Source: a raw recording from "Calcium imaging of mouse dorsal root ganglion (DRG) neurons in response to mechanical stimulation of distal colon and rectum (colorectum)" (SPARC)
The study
The authors keep the colorectum, spinal nerves and DRGs connected ex vivo in warm Krebs solution, stimulate the colorectum mechanically (distension, mucosal shear) and then chemically, and image ganglia to find which neurons respond and where they lie.

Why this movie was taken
It is one of many recordings across mice, ganglia and stimuli, not chosen for what it shows. T12 ganglion, male mouse, 17.2 weeks, saline group. VGLUT2 sensory neurons express GCaMP6f (brighter when calcium rises); widefield. The file name indicates mucosal shear (fluid flow along the colorectal lining); onset times are not recorded. Only a small share of a ganglion's neurons serve the colon. Top: fluorescence, reduced in size. Bottom: same field, aligned, each spot's rise over baseline relative to its surroundings (black none, white 4%), lightly smoothed; it hides whole-field changes, and focus shifts, movement or debris can light it up. Rings or crescents when tissue shifts are probably dust on the optics. 175 frames, about 0.2 s apart, 0 to about 35 s (timed from this mouse's other recordings); one in 12 kept, so brief events can be missed. Scale unknown. No labels identify structures.

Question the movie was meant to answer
Do any neurons in this ganglion change calcium during mucosal shear, and if so, where and when?

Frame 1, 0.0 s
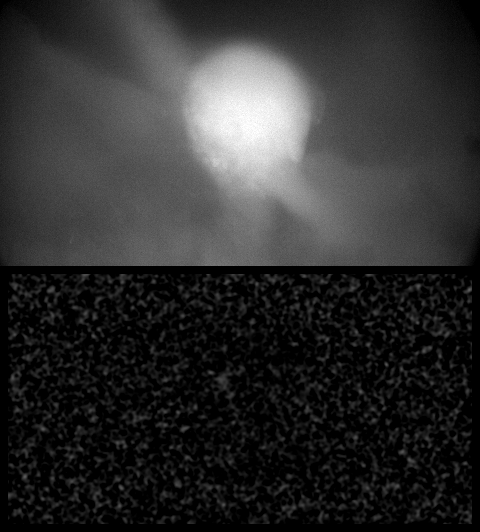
The rounded bright body is the T12 dorsal root ganglion, packed with sensory cell bodies. Fainter strands leaving its opposite ends are probably the dorsal root and spinal nerve, though nothing labels which is which. Each neuron sends one axon branch to the periphery and another toward the spinal cord. When flow shears the colorectal lining, mechanically gated channels in colonic endings should depolarise them. Spikes then travel to the ganglion and can invade the soma, where voltage-gated calcium channels open and GCaMP6f brightens, typically rising within a fraction of a second and fading over seconds as calcium is cleared. Because few T12 neurons serve the colon, a response should be sparse: isolated cell-sized spots rather than a glow of the whole ganglion.

At this moment the ganglion looks close to rest. Its strong fluorescence reflects resting GCaMP6f summed through many overlapping somata, with a few grainy, cell-like profiles distinguishable only near its lower edge, so brightness alone does not mean activity. The rise map is nearly all noise, apart from one faint, diffuse patch inside the ganglion, left of its centre. That could be a neuron with slightly raised calcium or a small focus difference; whether it grows or fades will help decide. Whether shear has begun is unknown.

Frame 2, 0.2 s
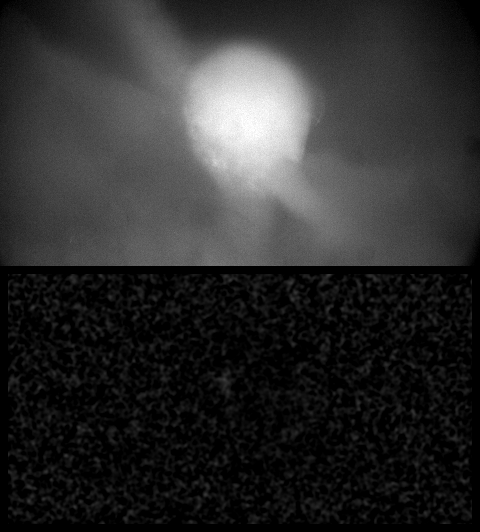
No ganglion neuron has clearly begun a calcium response in this interval. The faint patch left of the ganglion's centre is still there at about the same strength, while the speckle around it has rearranged and dimmed slightly. Random noise would not be expected to return in the same place, so the patch probably reflects a real but very small difference from baseline.

Its persistence does not identify the cause. A neuron clearing calcium after earlier spikes would look nearly unchanged over 0.2 s, because GCaMP6f and somatic calcium usually take longer than that to decay. A slight focus difference would also hold steady. The patch's soft, irregular outline could be a soma blurred by overlying tissue, but no distinct cell stands out there in the fluorescence. A neuron newly driven by shear should brighten steeply, and nothing here does, so the ganglion still appears close to rest.

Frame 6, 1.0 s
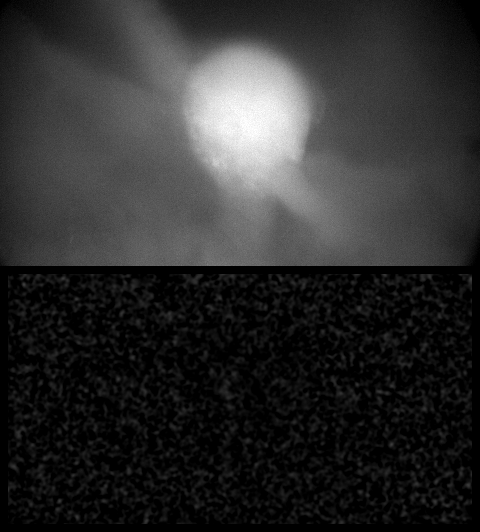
No ganglion neuron starts a calcium response over these 0.8 s, and the one candidate is weakening. The patch left of the ganglion's centre still recurs in about the same place, but it has dimmed unevenly until it barely stands out from the speckle. That argues against a neuron being recruited by shear, since continued firing should hold somatic calcium up or raise it further.

A slow fade would fit a neuron pumping out and buffering calcium left from spikes before the recording began, with GCaMP6f releasing its calcium over a similar time. Slight settling of the tissue toward its baseline focus could look the same, and at this strength the two cannot be separated. No other cell-sized spot persists in the ganglion, so its neurons give no detectable sign of shear-driven firing. Either flow has not started, or any response is too weak or too deep to detect here.

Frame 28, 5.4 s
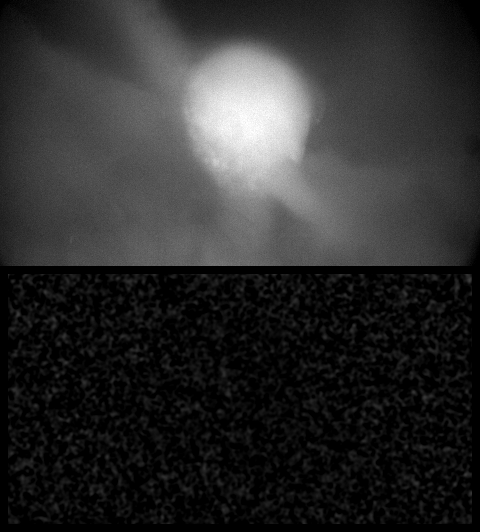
The ganglion's neurons show no strong calcium response to shear over these 4.4 s, but one soma left of the ganglion's centre may be firing weakly and repeatedly. Its patch returns faintly at about 1.8 and 3.4 s, then holds for about a second near 4.0 to 5.0 s at roughly 0.4% above baseline, before weakening again by 5.4 s. Short groups of spikes could lift somatic calcium this little and this unevenly, with pumps and buffers lowering it in between.

Sideways movement is a poor explanation, because the ganglion stays put to within a small fraction of a cell and its brightness is nearly flat at this site. A slow focus change, or noise on a small offset, remains possible. In recordings of the same ganglion made at another focal level, a compact neuron lies at this place and brightens, so a soma lying out of focus here is the likelier source.

No other neuron responds. If flow has begun, any other colonic afferents in view are firing too little, or lie too far from focus, to register.

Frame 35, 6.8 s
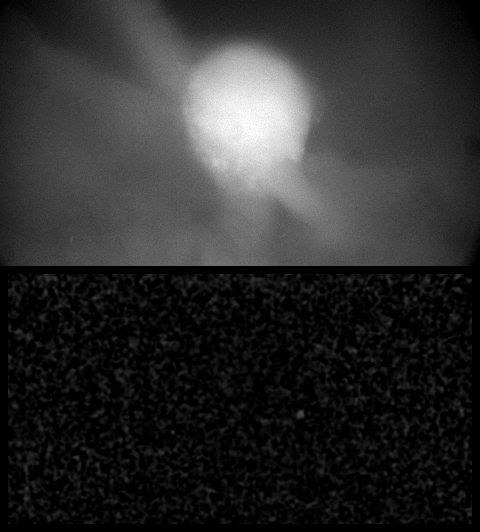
A single neuron at the ganglion's edge, close to where the lower strand leaves, is probably starting a calcium response. A compact, roughly cell-sized spot emerges there as a faint smudge at about 6.0 s. It stays in place and strengthens through 6.8 s, when it clearly exceeds the speckle. Unlike the wavering patch left of centre, it climbs steadily at one site.

A climb over most of a second fits a train of spikes, each opening somatic calcium channels and adding calcium faster than the cell can clear it. The rise is only about 1%, perhaps because widefield light from neighbouring somata dilutes it. Tissue movement could also brighten this border, but would more likely light a strip along it than one spot.

Apart from the patch left of centre, which is still faintly present, the ganglion stays quiet, as expected if few neurons serve the colon. Shear may be driving this cell, but without an onset time spontaneous firing remains possible; a later slow decay would support a calcium transient.

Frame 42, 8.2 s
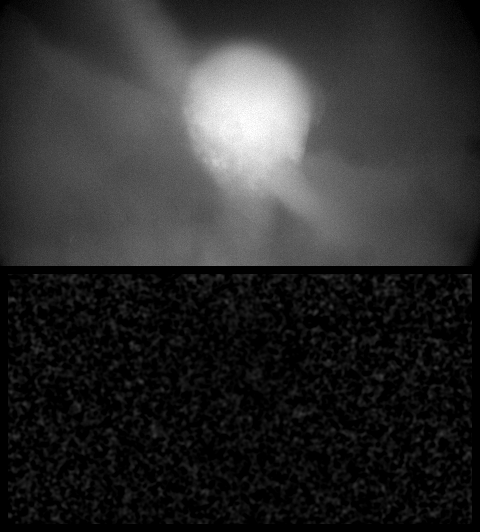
The neuron at the ganglion's edge, near the lower strand, peaks and then keeps much of its raised calcium instead of returning to baseline. Its spot is strongest at 7.0 s, drops to roughly 60% of that rise by 7.4 s, and stays near that level through 8.2 s, when it looks more diffuse.

A partial fall followed by a plateau suggests that firing slowed after the first burst but did not stop, so that calcium entering with each spike balanced what pumps and buffers removed. GCaMP6f would also smooth separate spikes into one raised level.

Movement explains this poorly. The spot's centre stays fixed apart from the speckle on its outline, no matching dark partner appears across the border, and the small residual shift of the ganglion would change brightness here far less than is seen. The spot is also as compact as clearly firing neurons in other recordings of this ganglion. No other neuron clearly responds in this interval, and whether shear drives this one is unknown.

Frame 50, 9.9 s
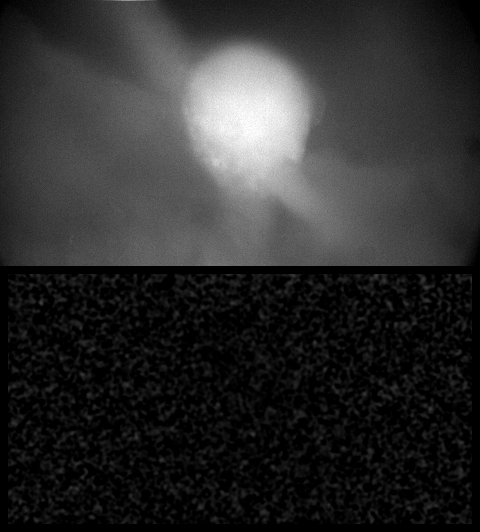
The neuron at the ganglion's edge, near the lower strand, probably fires a second burst on top of its still-raised calcium. Its spot strengthens from 8.6 s to a second peak near 9.1 s, slightly weaker than the first, and then declines through 9.5 s. At 9.9 s it is close to the speckle by eye but remains above baseline.

A second group of spikes would reopen somatic calcium channels before pumps and buffers had cleared the first load, giving this two-peaked rise. The spot occupies the same place as before and keeps the same compact, cell-sized form. A faint arc touches it at 9.1 s, but its centre does not move. Its slightly dark surround is no evidence for a shifted border, because comparing each spot with its surroundings tends to darken the rim around any bright cell.

A neuron therefore explains this site better than tissue movement. Only this neuron clearly stands out, so activity is sparse. Shear could be driving it, yet bursts separated by about two seconds could also be spontaneous.

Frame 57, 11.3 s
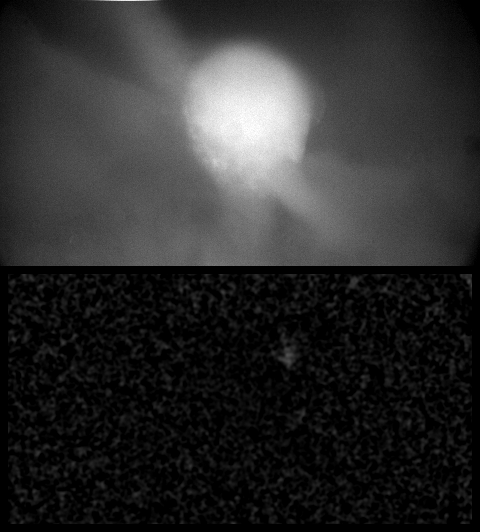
A neuron on the ganglion's flank, inside its margin and well away from the lower-strand site, is probably starting a calcium response. A diffuse rise appears there by about 10.3 s, becomes a stronger patch by 10.9 s and is still climbing at 11.3 s, at about 1%. It stays at one site while climbing for roughly a second, as expected if repeated spikes bring calcium into the soma faster than pumps remove it.

The patch is two to three times wider than the compact edge spot and spreads upward as it strengthens. A soma out of focus would look this broad, and a neighbouring soma may add to it. In another recording of this ganglion, focused at a different level, compact neurons lie at and just beside this place and brighten, which favours that reading. The ganglion's residual movement is too small to produce the rise.

The edge neuron near the lower strand is still fading: weak traces persist there at 10.5 and 11.3 s. The two rises thus overlap but start about four seconds apart, so no single event recruits both at once. Whether shear drives either remains unknown.

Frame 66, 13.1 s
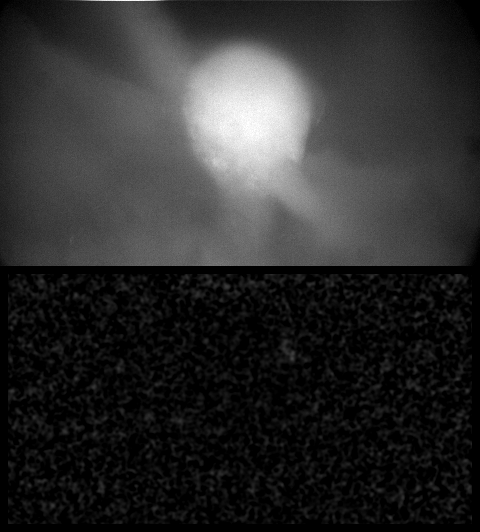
The neuron on the ganglion's flank has probably completed a small calcium transient and is now clearing it. Its patch is strongest and broadest from about 11.7 to 12.1 s, still only around 1% above baseline, then weakens through 12.5 and 12.9 s, leaving a small, broken remnant at 13.1 s. Continued spiking could have balanced calcium entry against clearance near the peak. Once firing slowed, pumps and buffers would lower somatic calcium while GCaMP6f released it, giving this gradual fade.

This is the strongest rise so far. It stays at one site for over two seconds, without streaking or a dark partner, and residual movement of the ganglion would change brightness here by only about a tenth of what is seen. The breadth of the patch suggests a soma out of focus, or two overlapping somata; a local focus change is less likely but not excluded.

The edge neuron near the lower strand keeps a faint trace until about 12.3 s and then reaches baseline, about six seconds after its rise began. Activity remains sparse, with one cell finishing as another peaks, and whether shear drove either is still unknown.

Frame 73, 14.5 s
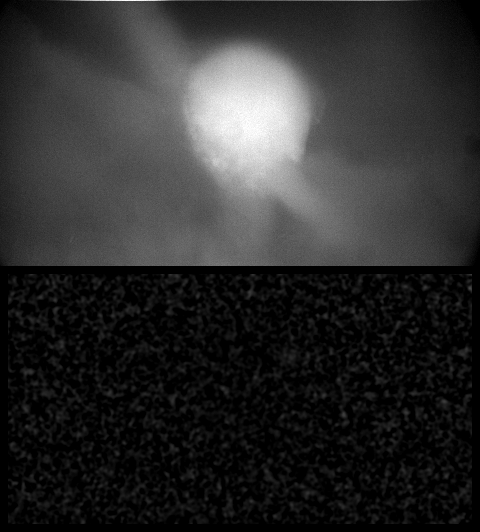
The neuron on the ganglion's flank is probably still clearing calcium, with no sign of a new burst. Its patch stays in the same place, faint and diffuse, through 13.7 and 14.3 s, and is barely above the speckle at 14.5 s. Its rise took about 1 to 1.5 s, whereas the fall from its peak near 12 s has already lasted more than 2 s.

That asymmetry is expected once spiking slows or stops. Calcium enters quickly through open channels, but pumps and buffers remove it more slowly, and GCaMP6f adds a lag of its own. The soft outline fits a soma lying out of focus. Slow focus relaxation could also leave such a tail, so the case is stronger but not settled.

No other neuron shows a persistent rise in this interval, so any shear-driven recruitment remains sparse and brief, and its link to flow is unknown.

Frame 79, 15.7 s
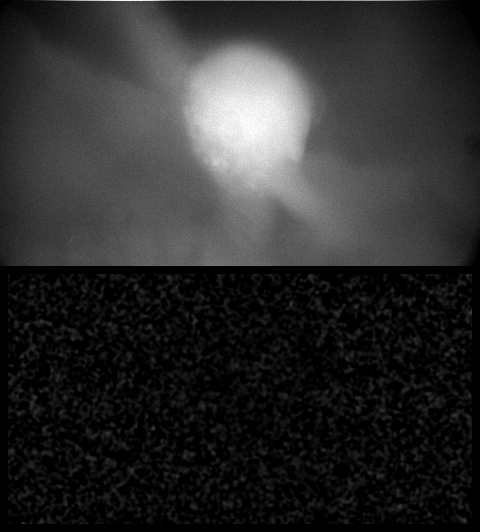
The neuron on the ganglion's flank has probably returned close to its resting calcium level. The last trace of its patch sinks into the speckle by about 14.9 s, and nothing clear returns at that site through 15.7 s. That makes the fall from its peak near 12 s roughly 3 s long, compatible with pumps and buffers clearing calcium from a soma after spiking stops. The endpoint is uncertain, because a remaining rise of a fraction of a percent would be lost in the noise, and slow focus recovery could end the same way.

No other neuron takes over. A faint smudge at the margin at 15.1 s lies beside the place where the edge neuron brightened, not on it, and does not persist, so it is too brief to count as a calcium transient in a soma. With both the edge neuron and the flank neuron back near rest, shear, if it is under way, is not holding any detectable neuron in sustained firing here. Both transients could equally have been spontaneous.

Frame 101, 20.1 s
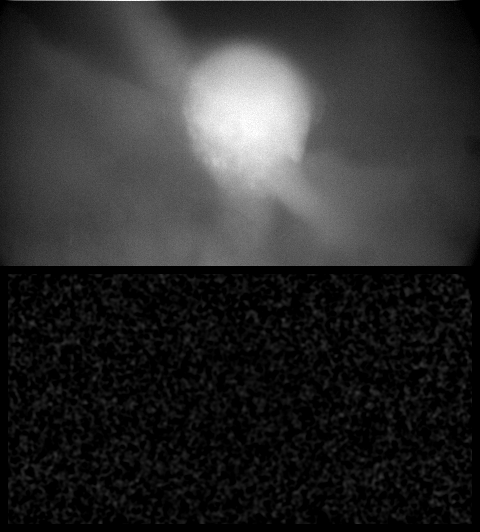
The ganglion's neurons show no detectable calcium response over these 4.4 s. The rise map is only shifting speckle, with no cell-sized spot that brightens and holds, and the flank neuron, the lower-strand site and the patch left of centre all stay dark. The flank neuron therefore does not repeat its possible transient, and its calcium is probably near rest.

A GCaMP6f transient in a soma usually lasts a second or more, so a strong burst should have been caught. Single spikes, or firing in deep somata diluted by widefield haze, could still be missed. Sustained flow would be expected to keep slowly adapting afferents firing, whereas rapidly adapting ones would fall silent soon after onset. This silence thus argues against strong, lasting recruitment here, but it cannot show whether flow is on, off or simply not sensed by this ganglion's neurons.

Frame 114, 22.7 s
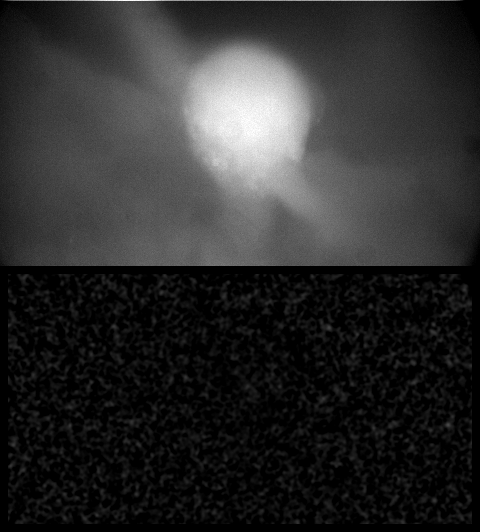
The ganglion's neurons remain without a detectable calcium response, extending the quiet period by another 2.6 s. The flank neuron and the lower-strand site do not rise again. At 22.7 s a faint, diffuse smudge lies near the ganglion's middle, but it is no stronger than the flicker between neighbouring frames, and the brightest specks lie outside the ganglion where there are no somata to respond.

The speckle is somewhat weaker over the bright ganglion than around it, so a 1% rise like the flank neuron's earlier one should still have stood out. The silence therefore probably means that no well-exposed soma is firing strongly, although a few spikes in a deep neuron could be lost in the haze. If that earlier transient was driven by shear, its neuron has not been driven detectably again; adaptation, a pause in flow or a spontaneous origin would all fit.

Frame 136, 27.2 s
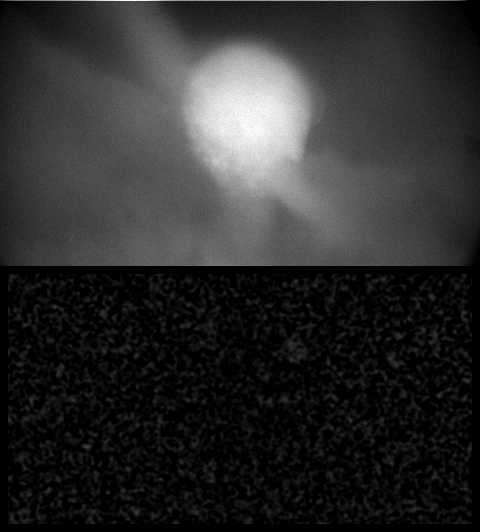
Two weak rises interrupt the ganglion's quiet period, and either could be a neuron taking up calcium, though neither is secure. The first appears at about 22.9 s inside the ganglion, right of its middle, peaks at 23.5 s, then holds at roughly half that strength until about 25.2 s and is gone by about 26 s. A short burst followed by slower clearance, or by a few further spikes, would give this quick rise and long tail. Brightness is nearly flat here, so sideways movement explains little. A broad, weak patch like this fits a soma out of focus.

The second appears between 26.4 and 27.2 s, just inside the ganglion's margin on the same side, higher up. That speed suits calcium entering during a burst. The patch overlaps the earlier flank patch, but its centre lies about half a patch width nearer the margin, so it could be a neighbouring soma or the same region seen slightly differently. It also lies on the steep border, and the field begins to jitter by a fraction of a cell at about 26.8 s, so movement may contribute. A fade over seconds at a fixed site would favour a neuron; shear remains unproven as the cause.

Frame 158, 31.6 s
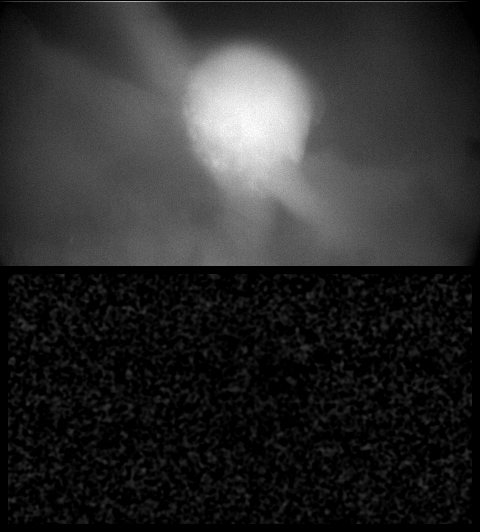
A neuron just inside the ganglion's margin, on the upper right, may have fired briefly, but its calcium does not clearly return to baseline. Its patch is strongest from 27.2 to about 28.2 s, weakens by 28.8 s and is close to the speckle by 29.4 s. Weak traces come back near the same place at 30.2 and from about 31.2 s, and brightness there stays a few tenths of a percent above its earlier level.

A rise within about a second, a short hold and a partial fade over about a second fit a brief spike burst, after which pumps and buffers lower somatic calcium and GCaMP6f releases it. The lingering offset could mean occasional further spikes. It could equally come from the tissue, because the field now jitters by a fraction of a cell, and at this steep border that alone could change brightness by about a third of a percent.

The compact form of the patch before 29 s, with no bright and dark pair along the border, still favours a soma, but the later traces cannot be trusted. No other neuron joins in. Activity stays sparse, without the sustained firing expected of slowly adapting afferents under steady flow, and its link to shear is unproven.

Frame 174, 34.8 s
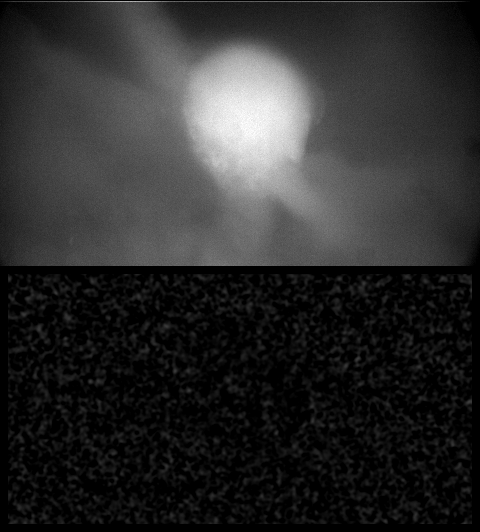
The upper-right site brightens weakly once more, and otherwise the ganglion's neurons end the recording quiet. A faint patch strengthens there to about 32.0 s and fades by 32.4 s, centred slightly nearer the margin than before. A few more spikes in the same or a neighbouring soma could do this. The ganglion's border is now changing too, though: a faint line follows the right margin at 34.8 s, and the rim above the ganglion darkens in the fluorescence. That pattern suggests slight movement or focus drift, so this last rise is weak evidence for firing.

Over the whole movie, the best candidates are the compact edge neuron near the lower strand, raised from about 6 to 12 s with two peaks, and the broader flank rise from about 10 to 15 s. Weaker ones lie left of centre in the first seconds, right of the middle near 23 to 26 s, and at the upper right near 26 to 29 s. All are about 1% or less, and none is strong or lasting. That fits a ganglion with few colonic afferents, but weak or out-of-focus firing could be hidden by the haze. Without a flow onset time, no rise can be assigned to shear.

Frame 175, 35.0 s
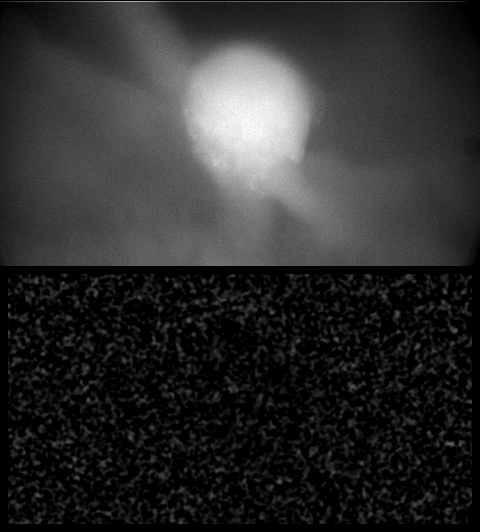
The ganglion's neurons show no detectable calcium response in this last 0.2 s. The speckle is stronger, but this happens across the whole field, including areas outside the ganglion where there are no somata. It matches the stronger speckle of the first frame, where there is likewise a neighbouring frame on only one side to smooth with, so it is noise and not many neurons firing together. No cell-sized spot clearly stands out, at the flank, upper-right or lower-strand sites or elsewhere in the ganglion.

The faint line along the right margin is lost in this noise in the rise map, but the fluorescence along that margin is still slightly raised, which fits slight tissue movement or focus drift. Calcium in a single soma would not brighten a strip of border.

The overall answer stays the same: two fairly convincing transients, a few weaker ones, and no strong or sustained recruitment. The recording stops here, so a response that began later would be missed.

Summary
The T12 ganglion holds sensory somata whose peripheral axons, in a small minority of neurons, reach the colon; in tracing work T12 holds only a few scattered distal-colon neurons and more that serve the proximal colon (PMC11263295). Shear should open mechanically gated channels in colonic endings. Spikes reaching a soma would then admit calcium, brightening GCaMP6f until pumps and buffers restore rest.

Here single neurons probably brightened one after another, weakly. From 0 to about 6.6 s a patch left of centre wavered, holding best at 4.0–5.0 s. A compact, cell-sized spot at the edge near the lower strand rose from about 6.0 s, peaked at 7.0 and again at 9.1 s, and reached baseline near 12.5 s without moving. A broader flank patch rose from about 10.3 s, peaked near 12 s and faded by 15 s. Quiet followed until a rise right of the middle (22.9–26 s, peak 23.5 s) and one near the upper-right margin (26.4–29 s, with weak traces to 32 s). The rises were about 1% or less.

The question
The movie answers the question only partly. Two neurons probably changed calcium. One lies at the ganglion's edge near the lower strand, at about 6–12 s; it is sharp at 6.8 s, and its second peak at 9.1 s lies in exactly the same place. The other lies inside the upper-right flank, at about 10–15 s, and is still visible, though broken, at 13.1 s. Three weaker candidates are the patch left of centre, the rise right of the middle and the upper-right rise; the last overlaps the start of slight jitter at a steep border and is the least secure against movement. Strong, widespread recruitment was not detected, but weak or out-of-focus firing could be missed. Without an onset time, no rise can be assigned to shear.

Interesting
1. The edge neuron also brightens, at the same place, in this ganglion's recording labelled as probable distension. It could be a muscular-mucosal afferent, the class that responds to both shear and distension in lumbosacral ganglia (PMC6513768), or a neuron that fires spontaneously. Confidence is low. Repeated, timed shear and distension with no-flow controls would separate these.

2. The candidates start at different times, seconds apart, with no shared onset. Spontaneous firing would do this, but so might flow or a contraction reaching one receptive field after another. Confidence is very low. Filming the colon alongside the ganglion, and silencing colonic muscle, would test it.

3. The left-of-centre, flank and right-of-middle patches are broad here, yet compact spots lie at or close to the same places in recordings of this ganglion at another focal level. They are probably somata out of focus, which would also dilute their signals; the flank patch may combine two cells. Imaging several focal levels during one stimulus would settle which cells fire, and a calcium-insensitive fluorophore would exclude focus changes.

